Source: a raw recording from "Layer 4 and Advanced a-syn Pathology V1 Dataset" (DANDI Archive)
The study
Alpha-synuclein preformed fibrils, which seed Lewy-like aggregates, were injected into mouse primary visual cortex (V1). Neuronal calcium was then imaged in vivo, in layer 4 at 3-6 months after injection and, in other mice, at a more advanced stage.

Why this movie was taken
It is one of many runs collected to follow V1 activity over months; nobody chose it for what it shows, and it may be uneventful. It is a spontaneous activity run in live Scnn1a-Cre:GCaMP8s mouse 1778, 6 months after injection; whether the mouse received fibrils or was a control is not stated. Two-photon imaging of GCaMP8s, mainly in layer 4 excitatory neurons: brighter when they fire; aggregates are not labelled. Left: fluorescence, fixed contrast. Right: dF/F in the same field against each pixel's 30th percentile in this clip, black 0% to white +67%; fine speckle is noise, embossed edges are tissue motion. The clip is 150 frames over 59.6 s, 0.4 s apart, each averaging 4 raw 10 Hz frames (2155-2754 of 3000), so brief events are blurred. Frames were rigidly aligned (up to 1 px), smoothed and downsized; bleaching was not corrected. No scale is recorded; the picture may be rotated or mirrored.

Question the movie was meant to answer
What spontaneous activity, if any, do the labelled V1 neurons show, and how is it distributed over cells and time?

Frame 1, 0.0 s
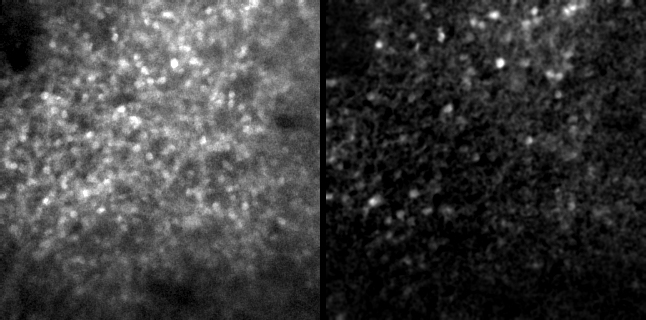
The excitatory neurons of layer 4 in mouse V1, marked by Scnn1a-Cre, receive thalamic input and pass it mainly to the upper layers through dense local connections, with inhibitory cells keeping their firing sparse. When one spikes, calcium enters through voltage-gated channels and binds GCaMP8s, which brightens quickly and fades over hundreds of milliseconds as calcium is pumped out. Without a structured stimulus, firing should reflect recurrent drive, thalamic input and arousal. Seeded alpha-synuclein could disturb that balance, but this animal's treatment is unknown and aggregates are unlabelled, so the run can only show how activity is shared among cells.

The labelled population is sparsely active at this moment, not silent: a small minority of cells is up and the diffuse signal is already slightly raised. Many small, closely packed somata glow above diffuse neuropil, yet only scattered ones rise clearly in dF/F: one strongly, a neighbouring pair moderately, and a looser cluster near one edge of the field where the surrounding neuropil also looks slightly raised. Baseline brightness therefore says little about firing; it also depends on expression and depth. The unlabelled gaps are probably blood vessels, and the dimmer flank may be poorly labelled or out of the layer. One frame cannot tell whether these cells have just fired or are still decaying from earlier spikes.

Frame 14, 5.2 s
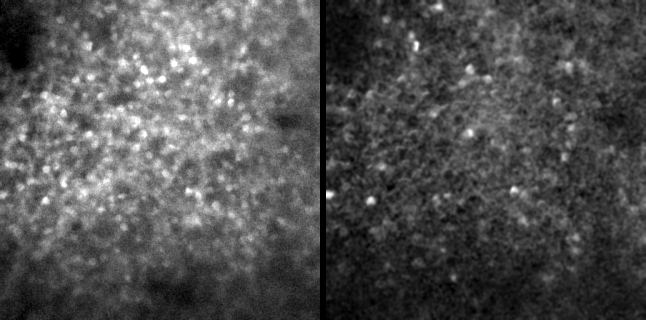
The layer 4 population passes from a brief diffuse activation through sparse, cell-by-cell firing into a second, broader activation. Diffuse signal peaks across the field at 0.4 s, most on the flank away from the gap, and is below baseline by 1.2 s. The strongly active neuron noted at the start stays bright to about 2 s and then fades, slower than GCaMP8s decay after a single spike, so it probably fired a burst that tailed off. Another soma stays raised throughout, suggesting repeated firing. Around 2.0-2.4 s several separate cells light nearly together and hold for over a second while neuropil changes little, so neurons can fire without recruiting their neighbours. Most lie in or near the dimmer flank, which therefore does contain labelled, active neurons. A rise in neuropil at 3.2 s lasts a single frame.

From 4.4 to 5.2 s diffuse signal climbs to about 20% above baseline as a different set of somata brightens. Neuropil pools many axons and dendrites, so this probably reflects shared recurrent, thalamic or arousal-related input. A small sideways tissue shift at 4.4-4.8 s would fit the animal moving, but a focus shift could contribute.

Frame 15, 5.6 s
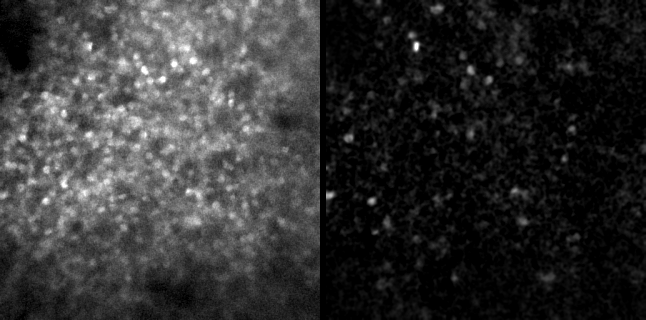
The broad activation ends almost as soon as it appeared, and the layer 4 population returns to sparse firing. Within 0.4 s the diffuse neuropil signal drops from about 20% above baseline to 3% across the field, while several somata stay raised. One soma near the unlabelled gap is the strongest and is still brightening against its surroundings, so it is probably still firing; two others on the opposite flank from the dim tissue also persist. Others that were bright at 5.2 s have dimmed sharply, as expected if they fired briefly and calcium is being cleared without further spikes. A soma that was inconspicuous before now stands out, which suggests that new recruitment continues cell by cell.

Such a field-wide fall could follow a short, weak synchronous volley. GCaMP8 transients are especially quick in thin axons and dendrites, which give it a strong neuropil signal (PMC10060165), and V1 neuropil is coherent over at least 200 µm (PMC5519560). A loss of light would dim every cell equally, yet inactive somata lose only about 5% of their contrast while the surrounding neuropil loses 15%. A focus shift with animal movement remains possible.

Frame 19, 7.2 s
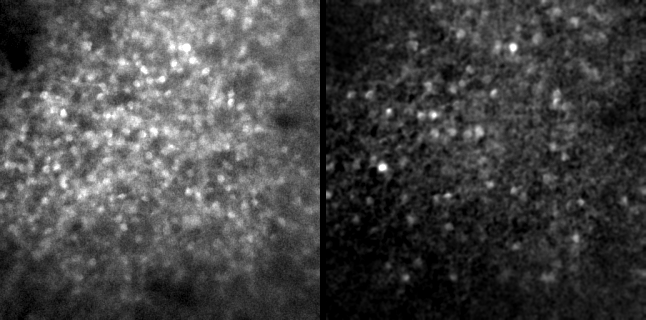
The layer 4 population quietens, then enters a second shared activation, broader and with more clearly recruited somata than the quiet spell before it. At 6.0 s the neuropil is at baseline and the strong cell by the unlabelled gap is fading, close to background by 7.2 s, consistent with calcium clearance after a burst. One previously quiet soma then fires hard at 6.4 s and stays bright to 7.2 s, so its spiking probably continues. A second climbs over 6.4-7.2 s.

Diffuse signal rises at 6.8 s, first on the flank away from the gap, and covers most of the field by 7.2 s, when a loose group of central somata joins and the number of active cells nearly doubles from its 6.4 s level. This graded build-up, with distinct cells rising, favours shared recurrent, thalamic or arousal-related drive. The early soma need not have triggered it. Slight embossing around some cells means a tilt or focus shift could still add to the neuropil rise.

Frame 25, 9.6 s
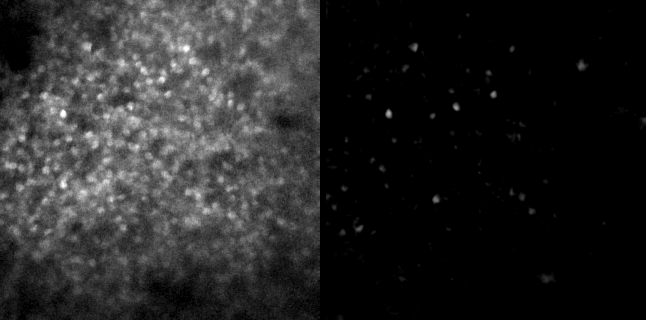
The second shared activation outlasts its diffuse signal: neuropil starts to fade by 8.0 s, just as the largest number of layer 4 somata is active, and sparse, cell-by-cell firing returns only by about 8.8 s. Cells in every part of the field take part, so the drive is widespread. The loose group of central somata recruited at 7.2 s fades by about 8.4 s. The soma that fired hard from 6.4 s dims from 8.4 s and is at about half its peak by 9.2 s, as expected if spiking slows and calcium is pumped out. Other cells take over: one central soma climbs to a peak at 8.4 s and stays raised, a neighbour brightens again at 9.2 s, and one on the opposite flank from the dim tissue is raised almost throughout, so it probably keeps firing.

At 9.6 s nearly the whole field drops below its own baseline within 0.4 s, while the active somata still stand out. There is little sideways motion, and inactive somata lose only about half as much contrast as the neuropil loses brightness, so reduced light alone does not fit. Waning shared input is plausible; a depth shift cannot be excluded.

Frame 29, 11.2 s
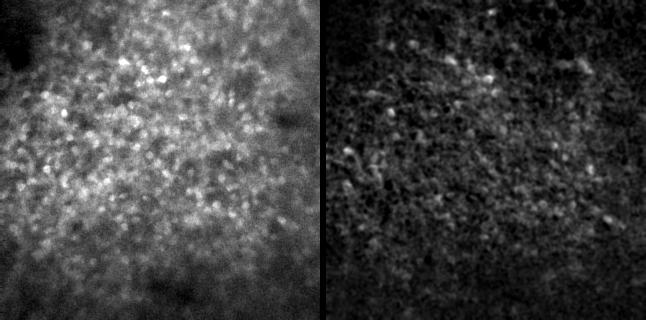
Layer 4 passes through its deepest field-wide lull so far and then an abrupt brightening that coincides with brain movement. By 10.0 s the diffuse signal is about 19% below baseline and only a few somata stand above theirs: the strong one on the flank with the gap, already raised at 9.6 s, and two central cells. The central two weaken, as expected if calcium is being cleared with little new spiking, but the gap-side cell keeps its height above its surroundings and probably still fires. Diffuse signal returns gradually at 10.4 and 10.8 s, first on the flank away from the gap, but remains below baseline. This graded recovery makes a real lull in shared input plausible, and the number of active somata falls with it.

At 11.2 s nearly the whole field brightens within 0.4 s. Several somata stand out, including a neighbouring group above the centre, but paired dark and bright edges show a small sideways tissue shift. The animal probably moved. Running depolarises V1 at its onset, but its effect on baseline firing is mixed (PMC5883328), so real recruitment is possible while a focus change could produce part of this rise.

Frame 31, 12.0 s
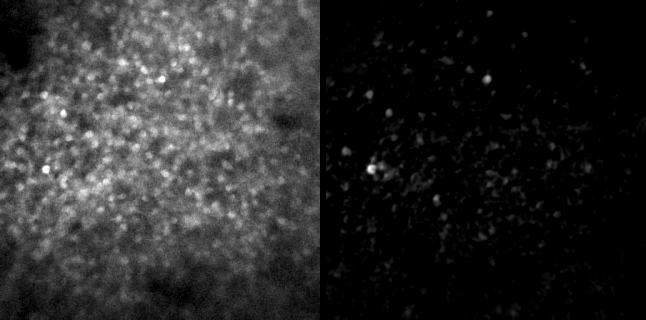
The broad brightening lasts through 11.6 s, then collapses by 12.0 s and leaves a few layer 4 neurons clearly active. One soma in the densely labelled tissue near the edge of the field climbs at 11.6 s and is the brightest at 12.0 s, while the neuropil around it falls. Focus cannot easily explain that opposite change, so this cell is probably firing a burst. Another, above the centre, peaks at 11.6 s and is still raised, now as a round, soma-shaped spot; a few weaker somata also persist, consistent with recent spikes whose calcium is still being cleared.

Diffuse signal drops below baseline over most of the field within 0.4 s as the tissue shifts sideways again by a fraction of a soma's width. Inactive somata lose about half as much contrast as the neuropil loses brightness, so dimmer light alone does not fit; the shift in tissue and an end to shared input could both contribute. Of the neighbouring group noted at 11.2 s, only one cell stays clearly raised, so shared recruitment there was probably overestimated. Movement-linked drive to the few persistent cells remains possible.

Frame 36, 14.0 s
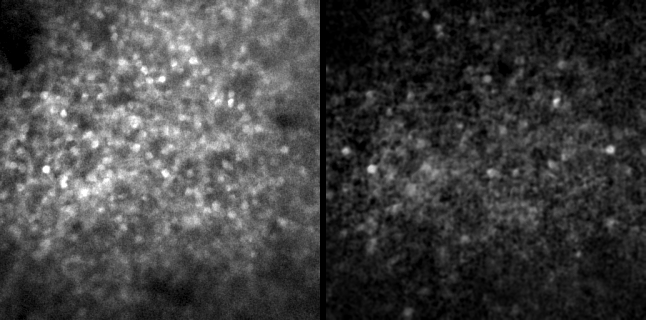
Layer 4 sinks into its deepest lull since the movement, then builds a third graded activation. At 12.4 s the neuropil is below baseline almost everywhere. The cell that burst at 12.0 s dims sharply by 12.8 s but then holds a modest plateau to 14.0 s, as if it were still firing at a lower rate. The soma above the centre fades slowly, while another near the densely labelled edge stays raised throughout.

Diffuse signal recovers weakly from 12.8 s and is clearly higher by 14.0 s, mostly in the central, densely labelled tissue and toward the dim flank. Recruitment is staggered: one central soma brightens at 12.8 s, a central pair rises only around 13.2 s, one toward the flank away from the gap climbs over 13.2-14.0 s, and one at the far edge of that flank appears abruptly at 14.0 s. With almost no tissue displacement, this favours shared recurrent, thalamic or arousal-related drive.

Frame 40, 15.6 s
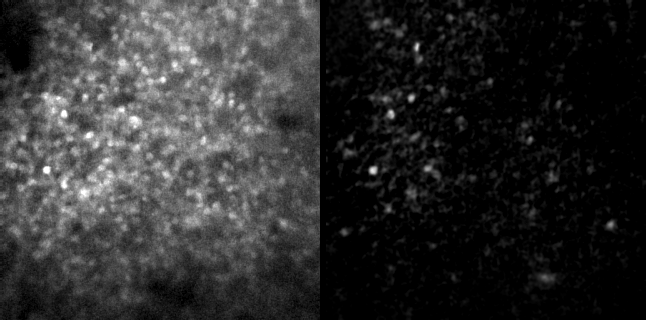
The third activation of layer 4 peaks and ends while its active cells turn over. Diffuse signal is broadest at 14.4 s, but embossing across the field then means movement may have added to that peak. The far-edge cell that appeared at 14.0 s is almost gone by 14.8 s, so it probably fired only briefly. At 14.8 s two neighbouring somata on the gap side brighten together as the neuropil weakens, then fade unequally; shared local input could link them, though one coincidence is weak evidence. A soma where the far flank meets the dim tissue rises and stays raised to 15.6 s.

The neuropil thins by 15.2 s and falls below baseline over much of the field by 15.6 s, while activity persists mainly on the gap side. There, one soma stays bright throughout, probably through repeated firing, and another climbs at 15.6 s. A field-wide light loss should not spare this side, so shared drive may have ended unevenly, or the focal plane tilted.

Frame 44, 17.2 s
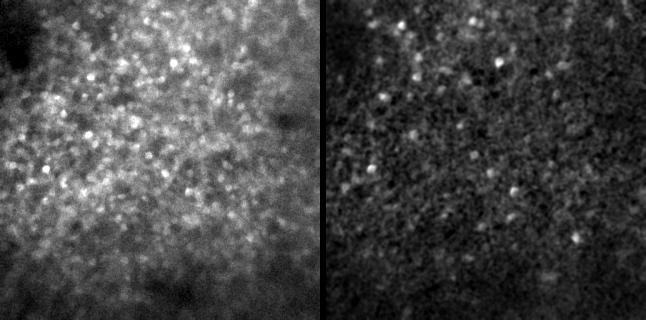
Layer 4 completes its lull and then enters a fourth broad activation, with individual cells joining in sequence. By 16.0 s even the gap side that stayed active at 15.6 s has fallen mostly below baseline, so that side lagged the lull and did not escape it. One soma there stays bright throughout, probably through sustained firing.

Diffuse signal returns at 16.4 s on the flank away from the gap, reaches the centre by 16.8 s and covers nearly the whole field by 17.2 s, the densely labelled edge below the gap coming last. This looks like an advancing front of shared drive, but with 0.4 s frames and no scale its speed cannot be judged, and a slow tilt of the tissue would look similar.

Real recruitment is clearer in single cells. One soma above the centre emerges at 16.8 s and becomes the strongest there at 17.2 s, while a nearby cell dims. Several others, including one bordering the dim flank, stand out only at 17.2 s, which fits staggered spiking better than focus alone.

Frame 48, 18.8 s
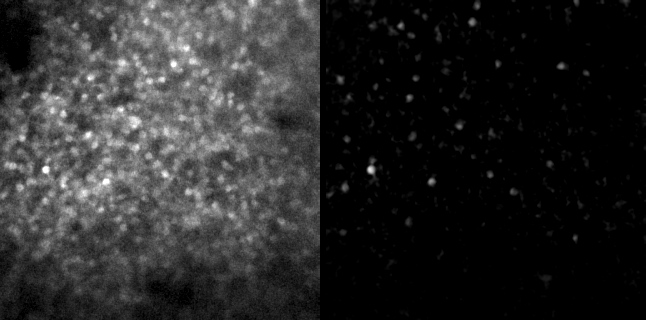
The fourth activation of layer 4 breaks up unevenly into staggered single-cell firing, then the diffuse signal collapses. By 17.6-18.0 s the neuropil falls first on the flank away from the gap and stays raised toward the gap, where the number of active somata is still growing and peaks only at 18.0-18.4 s. Shared drive may be ending unevenly, though embossing at 17.6 s makes tilt an alternative. The soma that led above the centre fades over the whole interval, as expected when spiking slows and calcium is pumped out, whereas the one bordering the dim flank drops within 0.4 s.

New cells join meanwhile. One on the flank away from the gap peaks at 18.0 s; two others light at 18.4 s and remain visible. A persistently bright soma below the gap stays strong, probably through repeated firing, while its immediate neighbour rises only briefly, so adjacent cells need not share sustained drive.

At 18.8 s the neuropil drops below baseline almost everywhere within 0.4 s, sparing only active somata. Inactive somata lose only a third as much contrast as the neuropil loses brightness, so the fall is not simply dimmer light; waning input fits, and a depth shift remains possible.

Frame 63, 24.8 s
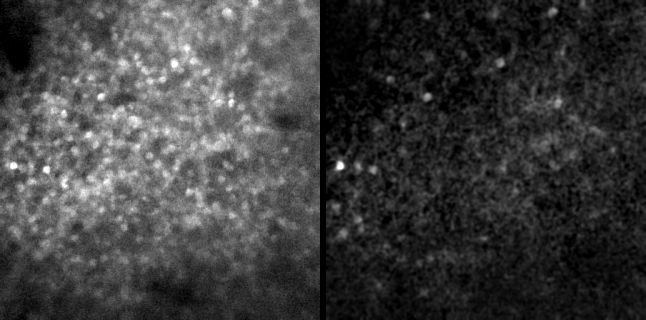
Layer 4 recovers from the 18.8 s collapse into repeated, weak diffuse rises, while a few neurons carry most of the clear activity. By 20.0 s the neuropil has risen again and a soma at the field edge, near the persistently bright cell below the gap, is strongly active. It stays high to 22.4 s, sinks to about half by 24.4 s and recovers abruptly at 24.8 s, so it probably fired again. Its long-active neighbour weakens after 21.6 s, as expected if its spiking slows.

Recruitment elsewhere is briefer. A row of adjacent somata above the centre is raised at 20.8 s and gone by 21.6 s, perhaps sharing input, whereas a cell that lights nearer the gap at 20.8 s stays raised to the end, longer than a single burst would last.

Neuropil peaks briefly at 21.2 and 22.4 s. In the fall between them it is spared longest in the lower centre at 21.6 s, so drive may have ended unevenly, or the tissue tilted. It lies below baseline from 23.2 to 24.4 s, then rises broadly by 24.8 s with few new somata, so subthreshold or distant input, or a focus shift, could contribute more than local spiking.

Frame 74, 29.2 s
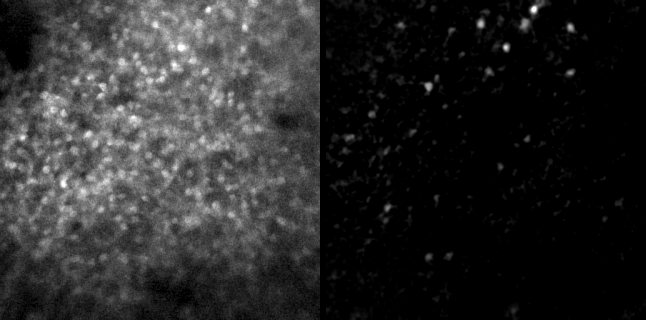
A few widely spaced layer 4 neurons fire nearly together, then fall back as a different set takes over. Between 25.2 and 25.6 s, four previously inconspicuous somata turn strongly bright: one above the centre, one toward the flank away from the gap, and two between the gap and the long-active edge cell. They stand out against weak neuropil, so a shared volley may have driven only a few cells to burst. Diffuse signal peaks just afterwards, at 26.0 s, mainly toward the dim flank. All four cells fade over the next 2-4 s. The one toward the far flank drops by 27.2 s, then holds a low plateau, suggesting residual spiking. The edge cell, active since about 19.6 s, is lost by 29.2 s.

The neuropil thins from 26.4 s, partly recovers at 28.4 s, then falls below baseline almost everywhere at 29.2 s. Several somata near the edge of the field beyond the centre build up from 28.0 s and are bright by 28.8 s, before that fall and while other cells are still visible, so they probably fired. Tissue shift at 28.8 s means a depth change could still have helped bring them into view.

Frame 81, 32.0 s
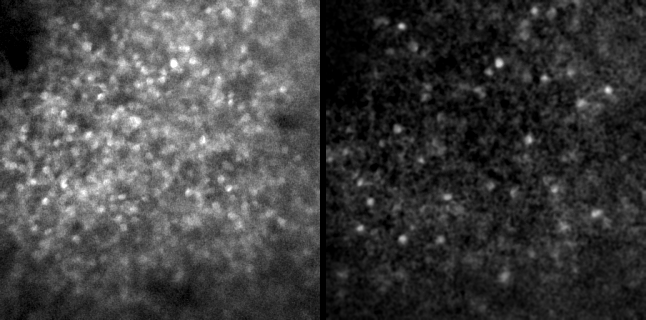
Layer 4 climbs out of its lull over nearly 3 s, moving from a few active cells near the edge beyond the centre to many thinly scattered ones. The edge group noted at 29.2 s fades unevenly by 31.2 s while another cell near that edge brightens, which fits separate bursts better than a depth shift alone. Above the centre, one soma peaks at 30.4 s, then dims as its close neighbour becomes the strongest at 31.2 s and starts to fade by 32.0 s. Local excitation could link the two, but independent bursts would look similar.

Diffuse signal returns first on the flank away from the gap and covers much of the field by 31.2 s. Recruitment follows: two nearby somata on that flank rise at 31.6 s, and by 32.0 s cells stand out singly across the field, including the dim flank. This graded sequence with little embossing favours weak shared drive that brings only a minority of cells to spike, though slow refocusing could add to the neuropil rise.

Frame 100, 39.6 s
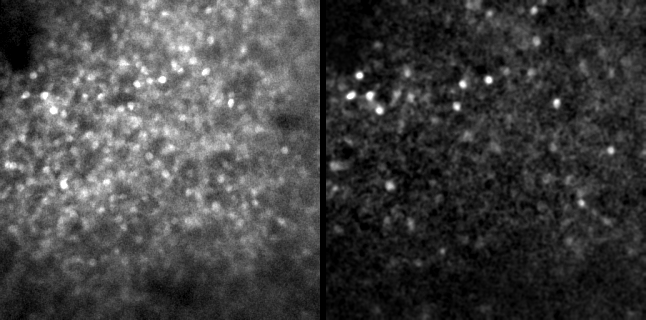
Layer 4 moves into its broadest recruitment so far, about twice the usual number of active neurons for some 6 s, and it narrows onto a local group beside the large unlabelled gap. One of an adjacent pair nearer the centre fires at 33.2 s and a soma by the gap at 33.6 s; a small cluster in the dim flank and a short chain toward it follow by 34.4 s. The pair and most of the chain have dimmed by 36.0 s, so they probably burst. The soma by the gap also decays, then fires again at 36.0 s. Neighbours join in steps: a second very strongly at 37.2 s and several more by 38.4 s, alongside a few cells above the centre and two far away.

Most of these cells remain bright at 39.6 s, which suggests repeated spiking. Shared input or local excitation could bind the group, though the distant cells argue for a wider drive too.

Neuropil falls on the flank away from the gap at 36.0 s, and embossing lasts through 38.4 s, so tilt or depth shift may contribute. Staggered onsets, a second burst in one cell, and activity that persists once the small shifts are removed favour real firing. Movement-related arousal may have supplied the drive.

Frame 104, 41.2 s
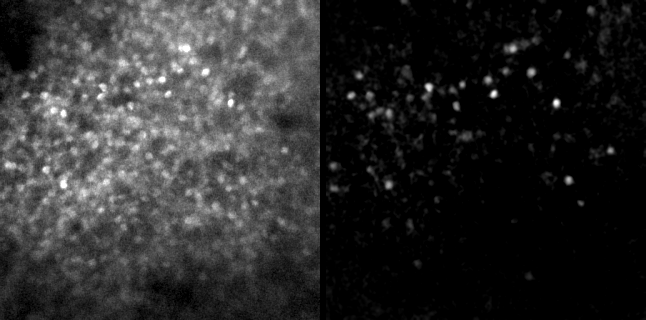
The group of layer 4 neurons beside the large gap winds down, and firing passes to cells above the centre and toward the flank away from the gap. The group's members dim one by one: two weaken by 40.4 s, while another holds until then and drops by 40.8 s. All are weak by 41.2 s, as expected if each cell stops spiking at its own time and calcium is pumped out. This staggered decay speaks against a lasting focus change.

Recruitment is also staggered. A soma on the far flank brightens abruptly at 40.4 s, and one above the centre at 40.8 s, just as its neighbour is fading. A row of adjacent cells higher up climbs gradually from 40.0 s, perhaps through shared input. One far-flank soma stays bright throughout, probably through repeated firing.

At 41.2 s the neuropil falls below baseline over most of the field within 0.4 s, while active somata persist and one toward the gap, climbing since 40.4 s, becomes strong. The total number of active cells hardly changes in that step, so the diffuse fall is not a sudden stop of local firing; waning input to their fibres fits, and a depth shift could add to it.

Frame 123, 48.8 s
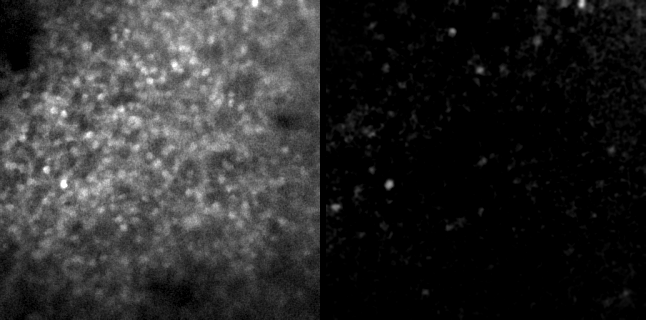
Layer 4 finishes the collapse seen at 41.2 s, then passes through diffuse activations that recruit few cells. By 42.4 s the neuropil is below baseline almost everywhere and it bottoms at 42.8 s, yet the soma toward the gap peaks at 42.0-42.4 s, then fades by 44.8 s. This opposite change indicates a burst. The bright far-flank soma dims over the same 2-3 s, as expected while calcium is cleared. New somata rise beyond the centre, toward the dim tissue, from 43.2 s as weak signal returns on the far flank, and another near the gap is bright at 44.0 s.

At 44.8 s diffuse signal covers the field and several somata above the centre brighten. One stays raised to 47.6 s, so it probably fired repeatedly, although a paired dark edge beside it shows some tissue movement. The neuropil stays low from 45.6 to 46.8 s and rises again at 47.2-47.6 s. At 47.6 s fewer somata are active than at any earlier moment, and only one far-flank cell, active earlier, clearly refires. That second rise is therefore mostly subthreshold or distant input, or non-neural. It has gone by 48.4 s, while a previously active soma below the gap brightens again from 48.0 s.

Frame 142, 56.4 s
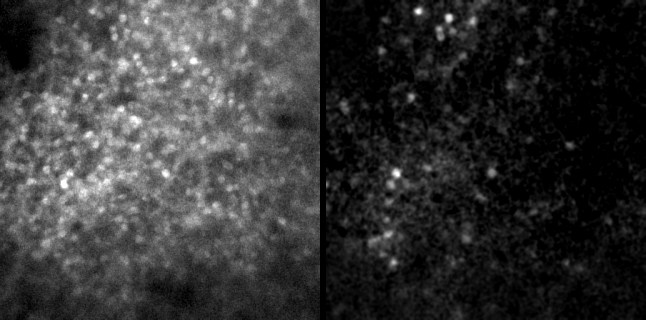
Layer 4 again concentrates its firing in a small local group, this time at the field edge between the large gap and the centre, while single cells elsewhere take turns. The gap side is favoured from the start: neuropil rises there alone at 49.2 s, and one soma at its edge is strongly active from 50.4 to 52.0 s. One member of the group is already raised at 52.8 s. Several neighbours join strongly over 53.2-54.0 s and stay bright to 55.2 s; by 56.4 s most have dimmed while one has fired again, so they probably fired repeatedly. Local recurrent or shared thalamic input is plausible, but few of these cells belonged to the 39.6 s group beside the gap.

The soma below the gap stays raised into 53.2 s and then weakens. A cell nearer the dim flank peaks at 52.8 s and fades, whereas another close neighbour fires only by 56.0-56.4 s, so adjacent cells burst separately.

Neuropil dips at 51.2 s, recovers first on the gap side and is broadly but briefly raised at 55.2 s. Because the group brightens before that peak, a uniform focus change cannot easily explain its activity, though it could add to the diffuse rise.

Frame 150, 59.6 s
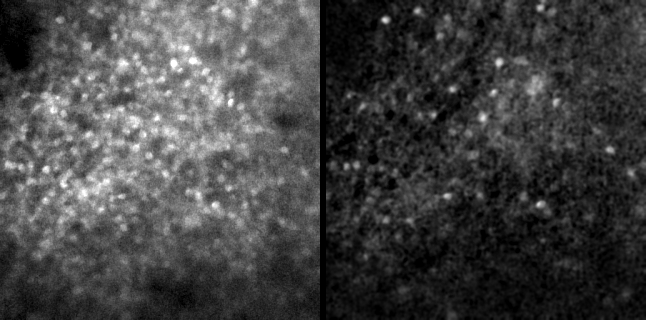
Layer 4 loses its local group, falls into another brief lull, then enters a final diffuse activation strongest on the flank away from the gap. The edge group stays bright to 57.6 s and still stands out at 58.0 s, when neuropil drops below baseline almost everywhere. Its members then fade unequally by 59.2 s as another soma closer to the gap climbs, which fits separate spiking and calcium clearance. Inactive somata lose only about half as much contrast as the neuropil loses brightness at 58.0 s, and the tissue hardly moves sideways, so waning input is likelier than dimmer light.

Three somata above the centre and toward the far flank stand out at 57.6 s: the one above the centre strengthens to the end, a neighbour active since about 55 s keeps fading, and the third is nearly gone by 59.2 s. Several more join at 59.2-59.6 s as surrounding neuropil brightens, but the total of active cells barely changes, so the diffuse rise again outruns local recruitment; refocusing could add to it.

Over the minute, activity remains sparse and turns over across cells, with occasional local groups. Diffuse rises are weaker evidence for population events, and none of this identifies synuclein's effect.

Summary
Layer 4 excitatory neurons in V1 receive thalamic input and excite one another, while inhibition keeps their firing sparse. GCaMP8s brightens as spikes let calcium in and fades as it is pumped out. Over this minute the labelled cells fired sparsely, with the active set changing every few seconds. Single somata burst (0.0 s, 6.4 s), and some stayed raised for seconds, such as an edge cell from about 19.6 to 28.4 s with one dip. Diffuse activations came near 0.4, 5.2, 7.2, 14.4 and 17.2 s; somata joined most clearly at 7.2-8.4 s and 17.2-18.4 s, often peaking just after the diffuse signal. Four scattered cells brightened together at 25.6 s. The broadest recruitment ran from 33.6 to 39 s, about twice the usual number of active cells, and narrowed onto a local group beside the large gap. Another group near the field edge was active around 53-57.6 s. Field-wide falls (5.6, 9.6, 18.8, 41.2, 58.0 s) took 9-17% of the neuropil signal within 0.4 s but only about half that or less from the contrast of inactive somata, so they are not simply light loss; shared input that waned is plausible, with depth shift not excluded.

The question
The movie answers this partly. It clearly shows spontaneous activity: a small, changing minority of somata rises well above its surroundings, spread over the labelled field and occasionally into the dim flank (2.4, 17.2, 34.0, 39.6 s). Of about 250 somata measured, roughly 9 to 52 were active at once, typically 24. These swings are larger than chance overlap of independent cells gives, so the population does share slow drive lasting seconds, most clearly at 7.2-8.4 and 33.6-39 s. Activity is usually scattered, with only a weak tendency for nearby cells to be active together, but is concentrated beside the gap at 39.6 s. Faster coordination is unresolved: the diffuse rises mix neuropil signal with possible focus changes, although their size did not follow sideways tissue motion. Spike counts, brief synchrony and event rates cannot be read at 0.4 s averaging, and nothing here identifies an effect of fibrils.

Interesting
1. Some neurons return repeatedly. The same soma above the centre stands out at 0.0, 17.2, 25.2, 31.2 and 59.6 s, and two far-flank cells at both 39.6 and 59.6 s. Over the minute, though, repeat events per cell are close to what random timing gives, apart from a handful of cells, so this is only weak evidence for a skewed distribution of excitability or input. Motion-corrected traces across all runs, compared with shuffled event times, would test it.

2. Neighbours beside the gap joined over several seconds and dropped out separately, inside a wider rise in recruitment. They could share input or excite one another, perhaps under arousal. Few of them took part in the later edge group. Confidence is high that they were active, low on cause. Faster imaging with pupil and running records, then silencing single members optically, could separate these.

3. Neuropil often rose with few somata joining (24.8, 47.6 s); at 47.6 s it was 10% above baseline while fewer somata were active than at any other time. Incoming axonal or subthreshold dendritic activity is possible, as are focus shifts or blood-volume changes. GCaMP8 gives strong, fast neuropil signals (PMC10060165), and V1 neuropil is coherent over at least 200 µm (PMC5519560), so speed and uniformity do not rule out a neural source. Confidence in one is moderate to low. Volumetric imaging with a calcium-insensitive reference label, plus axon-targeted GCaMP in thalamic inputs, would help.

